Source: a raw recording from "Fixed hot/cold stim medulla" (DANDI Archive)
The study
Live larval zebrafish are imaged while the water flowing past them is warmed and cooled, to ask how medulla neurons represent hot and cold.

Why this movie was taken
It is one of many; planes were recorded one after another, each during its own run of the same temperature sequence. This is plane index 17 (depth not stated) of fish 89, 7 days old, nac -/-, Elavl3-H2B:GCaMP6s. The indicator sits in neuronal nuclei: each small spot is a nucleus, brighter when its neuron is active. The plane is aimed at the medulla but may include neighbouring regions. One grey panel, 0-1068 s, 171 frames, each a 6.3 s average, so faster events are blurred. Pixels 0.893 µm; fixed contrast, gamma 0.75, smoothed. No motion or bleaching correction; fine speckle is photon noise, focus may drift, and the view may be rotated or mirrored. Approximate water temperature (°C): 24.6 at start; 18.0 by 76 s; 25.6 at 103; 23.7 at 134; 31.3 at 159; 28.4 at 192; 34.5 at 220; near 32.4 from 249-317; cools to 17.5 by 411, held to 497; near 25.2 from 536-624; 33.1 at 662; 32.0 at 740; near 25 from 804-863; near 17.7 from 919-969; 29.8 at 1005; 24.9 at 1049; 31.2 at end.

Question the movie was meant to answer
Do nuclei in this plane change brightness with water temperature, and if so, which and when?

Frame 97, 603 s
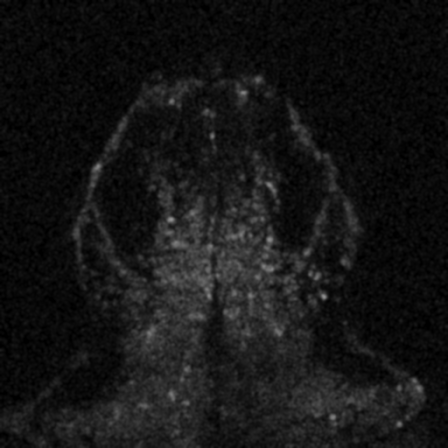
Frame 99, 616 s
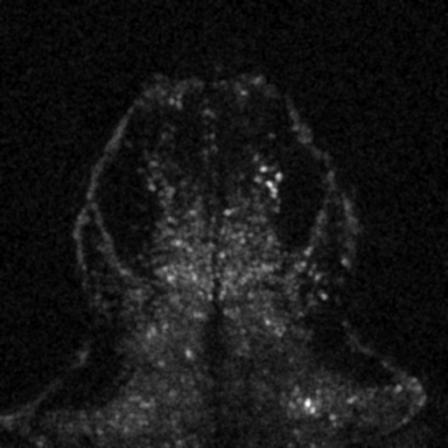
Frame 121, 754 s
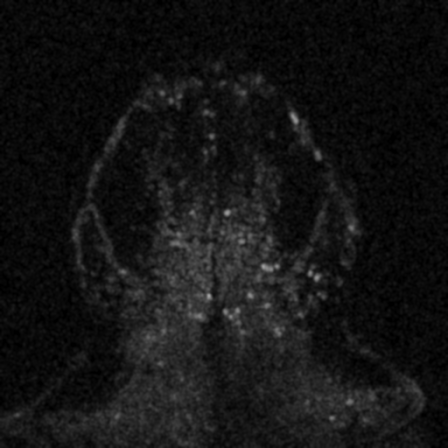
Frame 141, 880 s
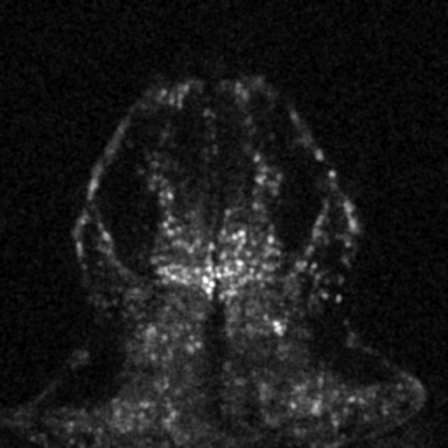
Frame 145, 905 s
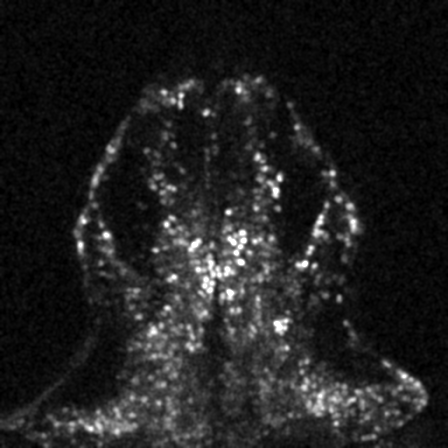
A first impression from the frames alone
Lateral cluster shows a hysteresis loop: on at about 27-30 °C going down, off near 23-24 °C going up. Seen in frames: the cluster is lit by 352-364 s and begins to glow at 760 s, when the water is still above neutral. It stays bright at 25 °C after heat (823, 854 s) but is faint at the same temperature after cold (578, 603 s), having gone dim by about 528 s. Inference: it may compare current temperature with a slowly adapting reference, a useful signal for a fish deciding whether its last movement took it somewhere cooler. Persistence for almost a minute at 25 °C exceeds nuclear GCaMP6s decay. Caution: edge spots on the same side are also visible at 25 °C after heat and weak at 25 °C after cold, so thermal focus lag could share the same history dependence.

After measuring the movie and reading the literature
Cold-responsive brain cells may remember earlier heat
In one recording of one zebrafish larva, a small group of cold-responsive hindbrain cells is about twice as bright in 25 °C water reached from heat as in 25 °C water reached from cold; shifting focus explains perhaps half of this, and the rest may mean the cells judge coolness against recent temperature.

A small lateral hindbrain cluster lights strongly whenever this larva's water is cold. The first reader noticed that its brightness depends on where the temperature came from. The pixels agree, with one caution: everything below rests on one cluster, in one fish, with one 25 °C hold after heat and one after cold.

Cooling from 32 °C, the cluster begins to rise near 29 °C and is clearly lit by 27-28 °C; warming from a long cold, it is back at that level by 22-23.5 °C, twice out of twice each way. At 25 °C it holds at 0.29-0.31 after heat and about 0.15 after cold; no frame of one hold overlaps the other.

The main threat is focus, and it is real. Tissue texture differs between the holds (0.68 against 0.93-0.94), and during the cold hold the cluster's brightness follows a focus measure (r=-0.79). Adding two focus measures to a plain temperature model raises its held-out R2 from 0.82 to 0.92, nearly the adapting model's 0.95. Part of the loop is therefore optical.

Part probably is not. With temperature and focus matched, the cluster is 0.31 against 0.19 (804 v 621 s); over the ten best pairs the ratio is 1.68, though these use only two cold-side frames. Sixty-five neighbours have a median ratio of 1.03 where the cluster reaches 2.7-2.8. With both holds left out of fitting, temperature plus focus predicts 0.28 v 0.21, short of the observed 0.31 v 0.16; an adapting reference alone predicts 0.31 v 0.20. Calcium decay and thermal lag bend the loop the wrong way, and a rate signal cannot last through a flat minute.

I favour a slowly, partly adapting reference, roughly the last minute, at even odds. Two facts count against it: brightness does not fade at 25 °C after heat, and the fading in steady cold, which looks like adaptation, also tracks focus (r=-0.93). Persistent or state-dependent activity remains possible. Use in navigation is untested.

The cluster was found in none of five other movies. Cold cells in general, focus-matched and not selected for the loop, lean the same way in three (47:3, 14:3, 17:8) and not in two (10:10, 6:12); only the 14:3 plane is well matched. This is therefore not a general rule of cold cells.

No paper for this dataset was found. The nearest opened, PMC4591370, already explains hysteresis in mouse cold receptors by slow TRPM8 desensitisation; a central fish example is all that might be new. A z-stack or red reference, with long 25 °C holds after heat and cold, would settle it.

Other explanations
1. Axial focus drift as sole cause: 0.2. For: the holds differ in focus; focus components nearly close the model gap; cluster tracks focus within the cold hold. Against: gap persists in matched frames (804 v 621 s), 65 neighbours do not share it, held-out prediction falls short. Decisive test, a z-stack or red reference, cannot be run here.
2. Circuit persistence, bistability or arousal/motor-dependent gain: 0.2. Fits the flat plateau; no behaviour channel, not testable.
3. Temperature probe lagging the fish, or pure cooling-rate signal: 0.05. Right sign on ramps, cannot give a flat minute at constant 25 °C; rate model cross-validates worse.
4. Calcium decay or fish lagging water: 0.02. Wrong sign; fitted lag about 0.
5. Edge spots as evidence of shared focus artefact: not supported; r with cluster 0.07 and -0.23. They do share a brighter 25 °C after heat, cause unknown.
Display and averaging: 6.3 s averages and smoothing cannot produce a minute-long difference at constant temperature; clipping affects the coldest frames, not the holds (cluster mean 0.15-0.31, peak ROI 0.8). A single plane, with no volume, is what leaves focus unresolved. Bleaching is the wrong sign (post-heat hold is later).

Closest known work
PMC4591370 (opened), the nearest: mouse corneal cold endings, model with recordings. Same: firing rises on cooling, stops on warming, adapts to a new static level, with explicit hysteresis attributed to slow TRPM8 desensitisation. Differs: peripheral and mammalian. Left as new: at most a central example, in a fish, with one from-heat v from-cold comparison at 25 °C.
PMC10624821 (opened): fly thermosensory neurons from non-adapting thermometers to fast rate-tracking ON cells. Same: change and absolute temperature both coded. Differs: insect, fast transients.
PMC12151342 (opened passages): larval zebrafish, temperature and behaviour mixed selectivity. Differs: about feedback from swimming; the passages read report no medulla cold cells.
PMC10641456 (not opened, opening seen): Drosophila larva responses to temperature variation.

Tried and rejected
Raw comparison of the holds without focus control (inflated). Lag-only and rate-only models. Edge spots as a shared-focus control. A loop in all cold cells: the focus-matched median in the main movie is 0.03 of amplitude, 12:10; unmatched plane 13 was 17:16. Loops plotted in a check (4 of 4 movies) were from cells chosen for a loop, so they are illustrations, not evidence of frequency. Cell-by-cell cross-validation: adapting v static better 91:70 main, 122:47, 44:17, 66:52, 46:50, 27:36; no focus terms there and an asymmetric grid of signs, so not relied on. The reader's argument that persistence exceeds GCaMP6s decay is not needed, as decay has the wrong sign on the cooling branch.

